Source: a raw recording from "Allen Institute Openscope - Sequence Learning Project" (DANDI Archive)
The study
Head-fixed mice on a running wheel passively watched three 2 s greyscale natural movie clips (A, B, C) while two-photon microscopy imaged four visual cortical areas at two depths each. It asks whether cortical neurons come to predict a learned sequence, and whether this is common to several areas.

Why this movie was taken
It is one of many recordings, not chosen for what it shows. It covers repeats 100-110 of 500 of A-B-C, 10 min into a training session, with one earlier training session on record. Awake male mouse 683238, 101 days old, Cux2-CreERT2;Camk2a-tTA;Ai93: GCaMP6f in upper-layer excitatory neurons brightens when a cell fires. Area PM, 277 µm deep. Left: fluorescence. Right: same field as dF/F over each pixel's median in this clip, black 0% to white +43%, with extra smoothing and dim pixels damped; flickering speckle is noise. Pixels 1.2 µm. 142 frames over 59.32 s, about 0.42 s apart, each averaging 4 raw frames, so faster changes are blurred. Motion-corrected by the authors. Clips run back to back: B is already on at 0 s, C starts at 0.8 s, A at 2.8 s, B at 4.8 s, then the cycle repeats about every 6 s. Recorded running speed is 0 throughout.

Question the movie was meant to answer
Which cells, if any, change brightness, when, and does this relate to the clip shown or its place in the sequence?

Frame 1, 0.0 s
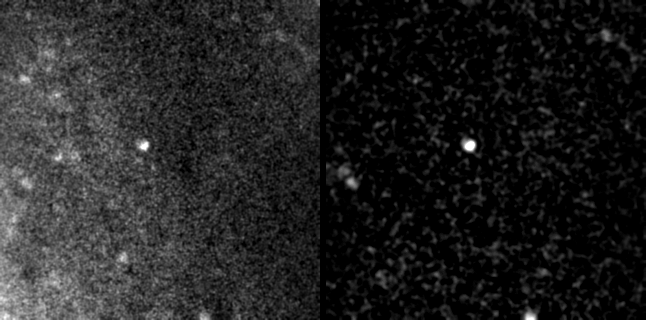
Excitatory neurons of the upper layers in area PM, a higher visual area, are being filmed here through their calcium. Each spike opens voltage-gated channels, calcium enters the soma, and GCaMP6f brightens within tens of milliseconds, then dims over several hundred milliseconds as calcium is pumped out. A cell's brightness therefore reports its recent firing. At 277 µm these are probably deep layer 2/3 or layer 4 cells, driven by V1, thalamus and local partners, and held sparse by inhibitory neurons that carry no label. The experiment asks whether their firing follows a particular clip, or its expected place in A-B-C, in a mouse that has been shown the order in one earlier session and is sitting still. Whether it has learned that order is part of the question.

Late in clip B, the population is mostly quiet. One neuron near the middle of the field stands far above its own median, and another at the bottom edge is also strongly active, so both have probably just fired bursts. Two neighbours near the left edge are raised more weakly, and one at the upper right is doubtful. Other somata are visible in raw fluorescence but sit near baseline, so resting brightness does not mean activity. One frame cannot separate a response to B from spontaneous firing; recurrence at the next B, from 4.8 s, would be the first test.

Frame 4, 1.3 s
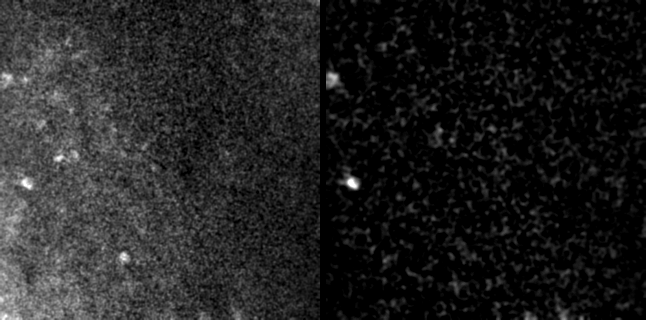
The active set is turning over across the B-to-C switch: the neurons that fired late in B fall silent while another near the left edge takes over. The central neuron dims steadily and is almost at baseline by 0.8 s, and the bottom-edge cell fades mostly by 0.4 s, as expected if spiking stopped and calcium was pumped out. The upper-right cell, doubtful before, reappears in place at 0.4 s and then fades, so it was probably a real, weak response.

The lower of the two left-edge neighbours builds from 0.0 s, peaks around 0.8 s and is falling by 1.3 s, while its partner fades. Its rise began before C, so C's onset cannot have started it; late B content, anticipation or spontaneous firing all remain possible. A second neuron, higher on that edge, brightens only at 0.8 s and is weaker by 1.3 s. Frame averaging leaves unclear whether it fired just before or just after C began.

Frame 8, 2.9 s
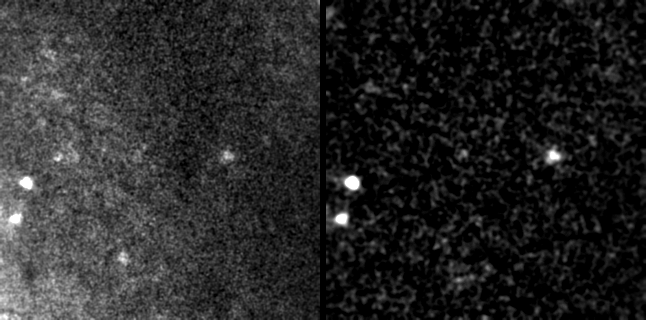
A small group of neurons becomes active together as C gives way to A, after a lull in mid-C. The left-edge cell that peaked early in C fades to near baseline by 2.1 s, then fires again, already very bright at 2.5 s and brighter at 2.9 s. A neuron just below it is already clearly raised at 2.5 s, at about 23% dF/F, and strong at 2.9 s; another right of the middle is only faint at 2.5 s but strong at 2.9 s. In between, the upper-right cell that was weakly active around 0.4 s rises from 1.7 s, peaks at 2.1 s and mostly fades by 2.5 s, a brief response within C.

The left-edge cell's second rise probably began before A came on at 2.8 s, and its lower neighbour's may have too, so late C content, anticipation of A or spontaneous firing could explain them. The right-hand cell could have been boosted by A's onset; frame averaging cannot separate these. Because the left-edge cell has now been active around both the B-C and C-A switches, selectivity for a single clip looks less likely. Shared input or local coupling might recruit the group; repeats will test that.

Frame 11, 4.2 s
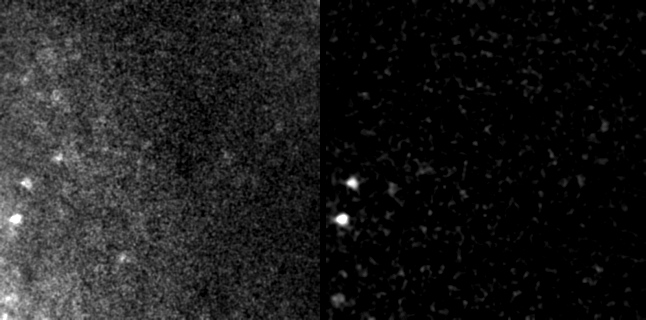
The group that fired together around the C-to-A switch comes apart during A, each neuron on its own time course. The neuron right of the middle is already dimmer at 3.4 s and near baseline by 4.2 s, as expected if it fired one short burst and then cleared its calcium. The upper left-edge cell falls more slowly and is still clearly raised at 4.2 s, so it probably kept firing at a lower rate, although its peak saturated the display and a large burst could also leave a long tail. The cell below it dims until 3.8 s, then brightens again at 4.2 s, which needs new spikes late in A, about 1.4 s after A's onset and before B.

Shared input may have started the group, but it no longer keeps them together. A cell just above the right-hand neuron is weakly active at 3.4 and 3.8 s, then fades. A faint rise near the lower left at 3.8 and 4.2 s remains doubtful.

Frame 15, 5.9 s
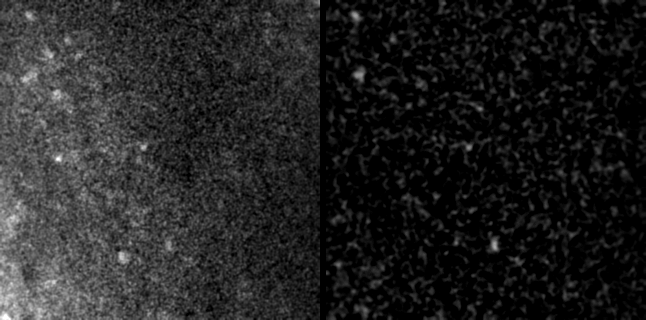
The active set turns over again as A gives way to B. Both left-edge neurons stop sustained firing: the upper dims from 4.6 s, while the lower stays very bright until then, falls by 5.0 s and is near baseline by 5.9 s, as expected while calcium is cleared.

The middle neuron, the same cell that was strong late in the first B, rises again at 4.6 s, holds about 24% dF/F from 5.0 to 5.5 s and is still slightly raised at 5.9 s. It was at 56% at 0.0 s, so it fires in both B presentations seen so far, but more weakly and earlier in this one. B begins at 4.8 s, within reach of frame averaging, so its start cannot be placed before or after B. A top-left neuron goes from baseline to very bright at 5.5 s, probably a burst well into B, and has largely faded by 5.9 s. A cell below it is raised more modestly.

The bottom-edge neuron stays quiet, so its earlier firing gains no support as a response to B. The middle neuron's recurrence is a first hint of a link to B, though two events at different points in the clip could still be chance.

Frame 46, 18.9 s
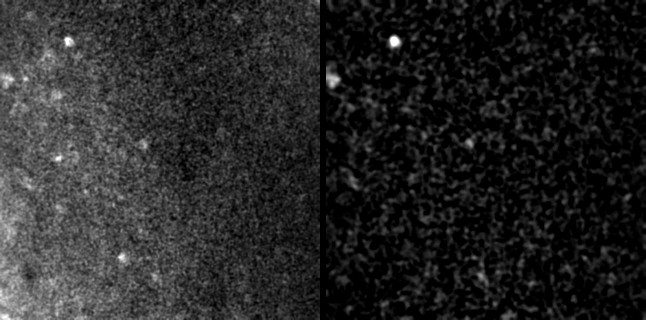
Part of the active set now returns at matching points in the sequence, so firing in some PM neurons looks tied to the clips. The top-left neuron, bright 0.7 s into B at 5.5 s, fires again 0.6 s into the next B (11.4 s) and 0.4 s into the one after (17.2 s), fading by 18.5 s. It also fires at 7.2 s, 0.4 s into C, so it favours B without being exclusive. The middle neuron shows no clear response to the B at 10.8 s, then fires strongly from 17.2 to 18.1 s and is weak as C starts. These repeats cannot separate B's content from its learned place.

The left-edge pair returns around the next A: the upper is very bright from 8.8 to 9.7 s, and the lower rises by 10.1 s, 1.3 s into A, much as it did at 4.2 s. In the following A the upper is only modestly active and the lower barely. A cell just below the middle neuron fires from 7.2 to 8.4 s in C, and the upper-right cell in B at 11.8 and 12.2 s.

After a lull from about 13 s, a neuron right of the middle, close to but distinct from the one seen at 2.9 s, fires around A's onset (14.7 to 15.1 s), dims, and rises again from late A into B, so it is not selective for one clip. An upper-left neuron joins by 18.1 s. At 18.9 s the left-edge cell first seen at 0.8 s brightens, again just as B gives way to C.

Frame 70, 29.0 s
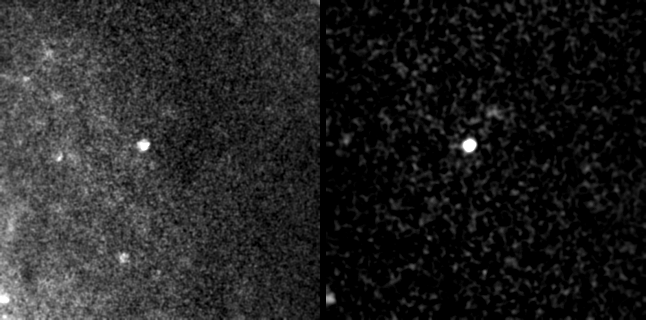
The middle neuron fires again at the same early point in clip B on two consecutive cycles, which strengthens its link to B. It is already raised at 22.7 s, very bright at 23.1 s, about 0.3 s into B, declines through 24.0 and 24.4 s, stays faint early in C and is at baseline by 26.1 s. It is still at baseline at 28.2 s, late in A, weakly raised at 28.6 s, and very bright at 29.0 s, about 0.2 s into B. Synaptic drive from B's opening, perhaps including the A-to-B transition, probably triggers a short burst. The first rises fall in frames within 0.2 s of B's onset, so frame averaging cannot show whether firing starts before B. Fixed order still prevents separating content from expectation.

The left-edge cell that lit at the B-to-C switch fires strongly in mid-C, with about 50 to 57% dF/F at 19.8 and 20.2 s, and modestly from 24.8 to 25.2 s early in the next C. With its event at 0.8 s this suggests a bias toward C, although it missed the Cs in between. The strongly firing upper-left neuron of 18.9 s fades by 20.6 s and does not return at the next B-to-C switch. The upper-right cell fires strongly at 23.6 s, 0.8 s into B, and is fading at 24.0 s; it also fired in B near 12 s. The top-left neuron is only weakly raised in that B.

A cell in the bottom-left corner is active from late C into A on both cycles, around 20.6 to 21.9 s and again from 26.5 s into B with dips. The upper left-edge cell that dominated the first two A clips is only modestly active near A's onset at 26.9 s.

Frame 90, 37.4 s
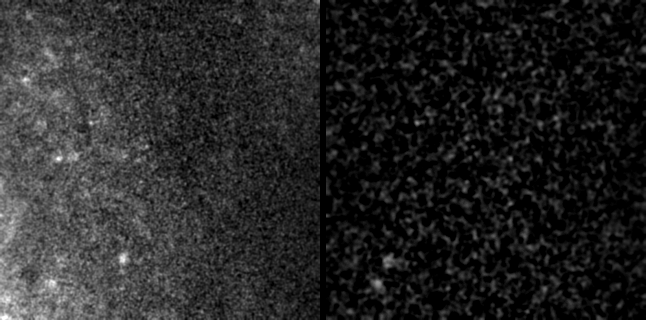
The population's answer to clip B varies from cycle to cycle, and not by the same factor in every cell. The middle neuron stays near its maximum from 29.0 to 29.9 s and fades by 30.7 s, yet in the next B it gives only a brief weak rise, about 19% dF/F at 35.8 s. So B favours its firing without guaranteeing a strong burst, perhaps because inhibition or internal state gates the same input. The top-left neuron answers both presentations, at 29.4 s (about 55%) and 35.3 s (about 33%), each 0.5 to 0.7 s into B and gone within a second, which strengthens its link to B. Because it still fires clearly when the middle neuron hardly does, a single gain change shared by all cells does not fit well.

Other cells join late in the first of these Bs: an upper-left neuron at 29.9 s, then a left-edge cell that peaks at 30.3 s and fades into C. An upper-left-of-centre neuron fires in mid-A at 33.7 s, then fades into B. A lower-left neuron is active from 35.3 s, strongest at 36.6 s and fading in C by 37.4 s, which suggests repeated spiking during B. A cell on the left border is bright at 36.2 s, again before C.

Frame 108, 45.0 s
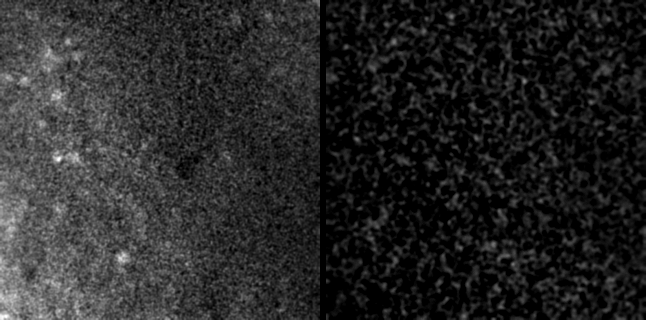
Activity passes between small groups of PM neurons over this cycle, with a lull at each C-to-A switch. The two lower-left cells weakly active in C are back at baseline by 38.7 s. In A (39.5 to 40.4 s) a left-side neuron and, more weakly, an elongated structure left of centre are active.

At 41.2 s, about 0.4 s into B, the left-side spot is brighter and elongated, mainly because an adjacent cell just above has fired, and a neuron below and to its right is clearly active. The middle neuron is only weakly raised, about 17% dF/F, which fits drive from B that varies in strength, and the top-left B-linked neuron shows no clear response. An upper-left neuron that also fired late in B at 29.9 s grows through this B to a peak at 42.5 s, shortly before C, then is silent by 43.8 s.

At C's start the left-side neuron and one below it fire strongly (42.9 s), followed at 43.3 s by the upper-left neuron that was strong at 18.9 s. That cell lies below and to the right of the top-left B-linked neuron, so this does not broaden the latter's tuning. The left-edge cell that favours C rises from 43.8 s and peaks at 44.2 s, at about 54%, in mid-C. All are near baseline by 45.0 s, just into A, so the strong C-to-A group of 2.9 s is not a fixed response.

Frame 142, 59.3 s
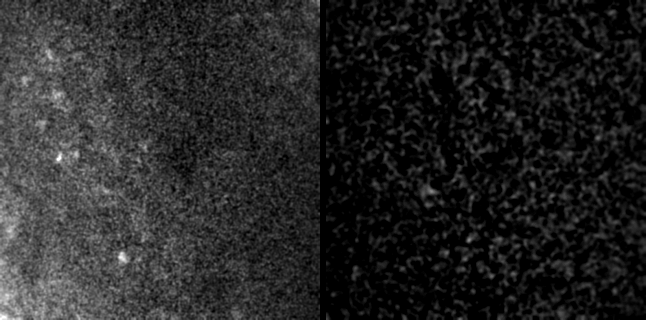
Most previously active neurons stay quiet from 45 s on, but the population is not silent: an upper-left neuron fires for about 3 s, from 46.7 s near B's onset until 49.6 s in C, at up to 38% dF/F. It also fired late in B at 42.5 s, so B may favour it too, with widely varying timing and duration. A cell on the left border joins at the B-to-C switch (48.4 s), and one left of centre fires briefly at 50.5 s, just before A. A left-edge neuron that fired in B at 30.3 s fires again at 53.9 s, 1.0 s into B.

The B-linked cells respond weakly or not at all. The top-left neuron is raised about 16 to 17% at 47.5 and 53.4 s, each 0.5 to 0.7 s into B, so its timing persists while its size has shrunk; it is not raised at 59.3 s, 0.5 s into the last B. The middle neuron shows no clear response to any of these Bs. Since another cell is firing strongly at 47 to 49 s, a fall in arousal alone is not an obvious explanation; adaptation to repeated clips or inhibition of particular cells could do it, but none is measured here.

After 54.7 s activity is sparse. An elongated structure left of centre is active at 57.6 s, 0.7 s into A, and fades by 58.5 s, as it did near 39.5 s in A, with a doubtful rise at 59.3 s in B; it may be a cell or a dendrite with a weak bias to A. Other faint spots are doubtful, because whole-field brightness also lifts briefly early in many B clips, even inside a dark vessel, probably from stray stimulus light. Over this clip, the evidence supports variable preference for B in a few cells, and cannot show sequence prediction.

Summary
Upper-layer excitatory neurons in PM integrate input from V1, thalamus and neighbours. When they spike, calcium entry brightens GCaMP6f for about a second. Firing here is sparse and passes between small groups while most somata stay near baseline.

Two neurons are clearly linked to B. The top-left neuron has the steadier timing: it rises 0.4 to 0.8 s into B at 5.5, 11.4, 17.2, 29.4 and 35.3 s, and weakly at 23.6, 47.5 and 53.4 s, with one clear event outside B, at 7.2 s in C. The middle neuron gives larger but less reliable responses: strong at 0.0 s and from about 17, 23 and 29 s, weak near 5, 35.8 and 41.2 s, with no clear response to the B at 10.8 s or to the last three.

Other cells lean toward other parts of the cycle. One left-edge cell fires in C (0.8, 18.9 to 20.2, 25 and 44.2 s). A lower one rises late in A (4.2 and 10.1 s, weakly at 16.4, 22.3 and 34.5 s), but also elsewhere. The group at the C-to-A switch (2.9 s) splits up. Two different upper-left neurons fire near the B-to-C switch, one at 18 to 19 and 43.3 s, the other at 29.9, 42.5 and 47 to 49.6 s. Activity is sparse after 54.7 s.

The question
Partly answered. Several neurons change brightness, and the top-left and middle neurons are convincingly linked to B, across about eleven B presentations of which nine are seen whole. The top-left neuron responds to eight of those nine, strongly to five. Links to C or to late A in the left-edge cells are probable, with several missed cycles. B always follows A here, so B's images, the A-to-B change and B's learned place cannot be separated.

Recordings of the same field on the neighbouring days help. On the day before, in fixed order, the middle and top-left neurons again fire mostly in B, and the lower left-edge cell rises 1.3 to 1.8 s into A on seven consecutive cycles. On the day after, in random order, the top-left neuron fires only in B, in two of six presentations, one after grey and one after another B, so B's images can drive it without A before them. The middle neuron then fires in B, in C and on a grey screen, so it is not a pure B cell. These are short samples, and none of them shows prediction.

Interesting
1. Response size varies cell by cell. The middle neuron is silent at 10.8 s, when the top-left one fires strongly, and an upper-left neuron fires hard at 47 to 49 s, when both are weak or silent. This argues against one shared change in arousal and fits a separate gain for each response, from inhibition, adaptation or chance. In V1, responses to a repeated movie keep their timing across weeks while their strength changes (PMC8397750). Pupil size, interneuron imaging and all 500 repeats would test this.

2. The middle neuron's signal begins in frames near 4.6, 22.7 and 28.6 s, very close to B's onset. This could be anticipation, but averaging over 0.42 s makes me unsure. Unaveraged frames aligned to the stimulus clock, and B clips omitted from the fixed order, would separate anticipation from a visual response. The late-A timing of the lower left-edge cell deserves the same test: in the random-order sample it gives no clear response to most A clips, which could reflect lost sequence context or day-to-day drift.

3. A lower-left neuron is steadily bright in raw fluorescence yet shows no dF/F event in this clip. In the previous day's recording the same cell carries a transient of about 57%, so it can still signal calcium. High resting calcium, tonic firing or excess indicator could explain the brightness; I am sure of the steadiness but not the reason. Targeted recording of its spikes, or checking for indicator in its nucleus, would help.

